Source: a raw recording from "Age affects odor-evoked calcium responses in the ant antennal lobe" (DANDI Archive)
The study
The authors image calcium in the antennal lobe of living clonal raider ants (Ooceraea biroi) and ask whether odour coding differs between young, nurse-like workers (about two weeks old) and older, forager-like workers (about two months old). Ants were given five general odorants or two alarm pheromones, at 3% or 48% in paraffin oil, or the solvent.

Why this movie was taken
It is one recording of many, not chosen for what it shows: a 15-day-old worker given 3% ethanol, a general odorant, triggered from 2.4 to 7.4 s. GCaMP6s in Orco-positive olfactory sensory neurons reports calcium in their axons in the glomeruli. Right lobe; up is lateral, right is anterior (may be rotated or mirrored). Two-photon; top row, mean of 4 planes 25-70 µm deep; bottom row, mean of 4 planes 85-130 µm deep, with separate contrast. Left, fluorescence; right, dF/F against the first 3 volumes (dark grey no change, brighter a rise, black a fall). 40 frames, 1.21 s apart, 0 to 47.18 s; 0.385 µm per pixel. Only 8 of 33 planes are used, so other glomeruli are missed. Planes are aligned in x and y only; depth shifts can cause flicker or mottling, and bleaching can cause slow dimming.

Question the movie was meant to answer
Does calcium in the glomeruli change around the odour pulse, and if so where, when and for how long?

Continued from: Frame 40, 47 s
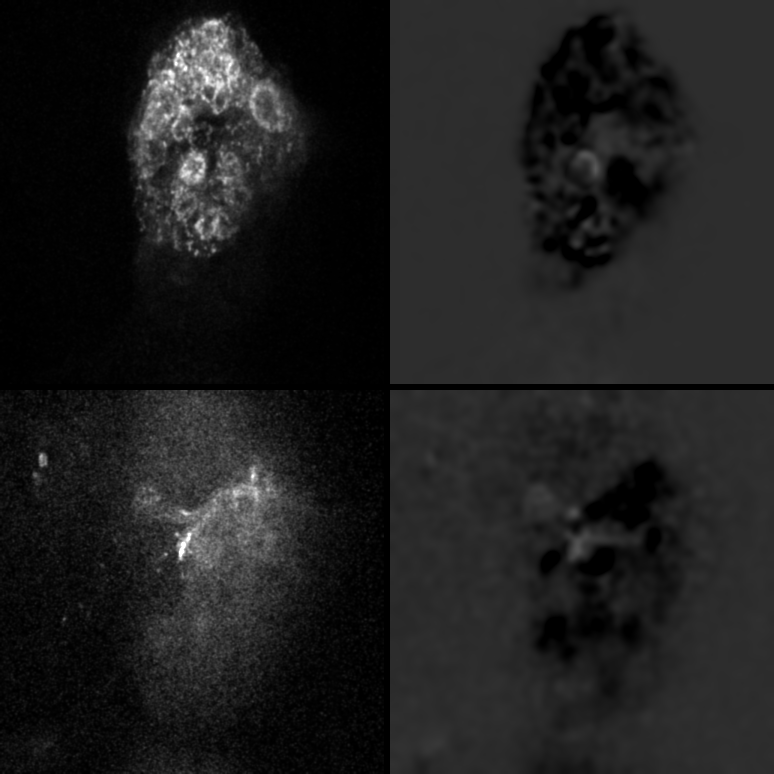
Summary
Olfactory sensory neurons carry odour signals from the antenna into the lobe, where axons sharing a receptor generally converge on one glomerulus. Odour-driven spikes let calcium into their terminals, which GCaMP6s reports. At 0 s the shallow lobe held packed, rim-bright glomeruli, and the deeper planes held axon bundles among sparser ones. During the pulse (2.4 to 7.4 s), one small anterior-margin glomerulus rose about 30% from 5 to 7 s and was near baseline at 8 s, but jumped back at 10 s for one volume; its neighbour swung up and down throughout. Through the rest of the recording, glomeruli appeared, vanished and changed outline while nearby axons changed course, so the tissue was probably moving in depth; the largest such change, between 1 and 2 s, came before odour could act. The shallow lobe also faded, staying near baseline until 6 s, then 16% below by 13 s and about 20% below from 22 s. Another recording from this ant, given an alarm pheromone, fades by nearly as much, so bleaching or slow drift is likelier than ethanol-driven inhibition.

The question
The movie answers this only partly. No glomerulus shows a calcium rise that can be tied to the pulse, so no location or duration can be assigned to an ethanol response. The best candidate, the anterior-margin glomerulus, had suitable timing from 5 to 8 s. However, its surroundings changed outline as it rose, and relative to the fading lobe it was similarly bright at 10, 16, 31 and 36 s without odour. By contrast, in another young worker given 48% alarm pheromone, one deep glomerulus rose by more than 50% during the pulse and stayed up for many seconds. The falls at 8 s and later do not establish inhibition, because borders and axon shapes changed with them. A weak response could be hidden by motion or lie in unsampled planes, and one trial cannot show that 3% ethanol is ineffective.

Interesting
First, the central glomerulus rises along its rim at 19 to 21 s and again at 47 s. Movement explains most of this: about nine-tenths of the variation in its brightness, relative to the lobe, can be predicted from changing outlines elsewhere in the shallow planes. The 47 s rise slightly exceeds that prediction, so spontaneous sensory firing is possible, with low confidence. Odour-free recordings with a calcium-insensitive reference label and three-dimensional registration would test it.

Second, the lobe seems to rock, with glomeruli at its anterior margin and centre moving oppositely near 36, 41 and 45 s, and the outlines at 36 and 41 s resemble those at 1 s, before the valve opened. I am fairly confident of movement, but not of its cause; gut or muscle contraction, perhaps with tilt, is a guess. Faster imaging while filming the mouthparts and abdomen could identify it.

Third, many shallow glomeruli have bright rims and dim cores, whereas the central one looks more filled. In honeybees, some sensory axons stay mainly in the outer region of glomeruli (PMC4148592), so terminal arrangement may differ between glomeruli here, though section depth could explain it and confidence is low to moderate. High-resolution stacks of fixed lobes with membrane and presynaptic labels would separate the two.

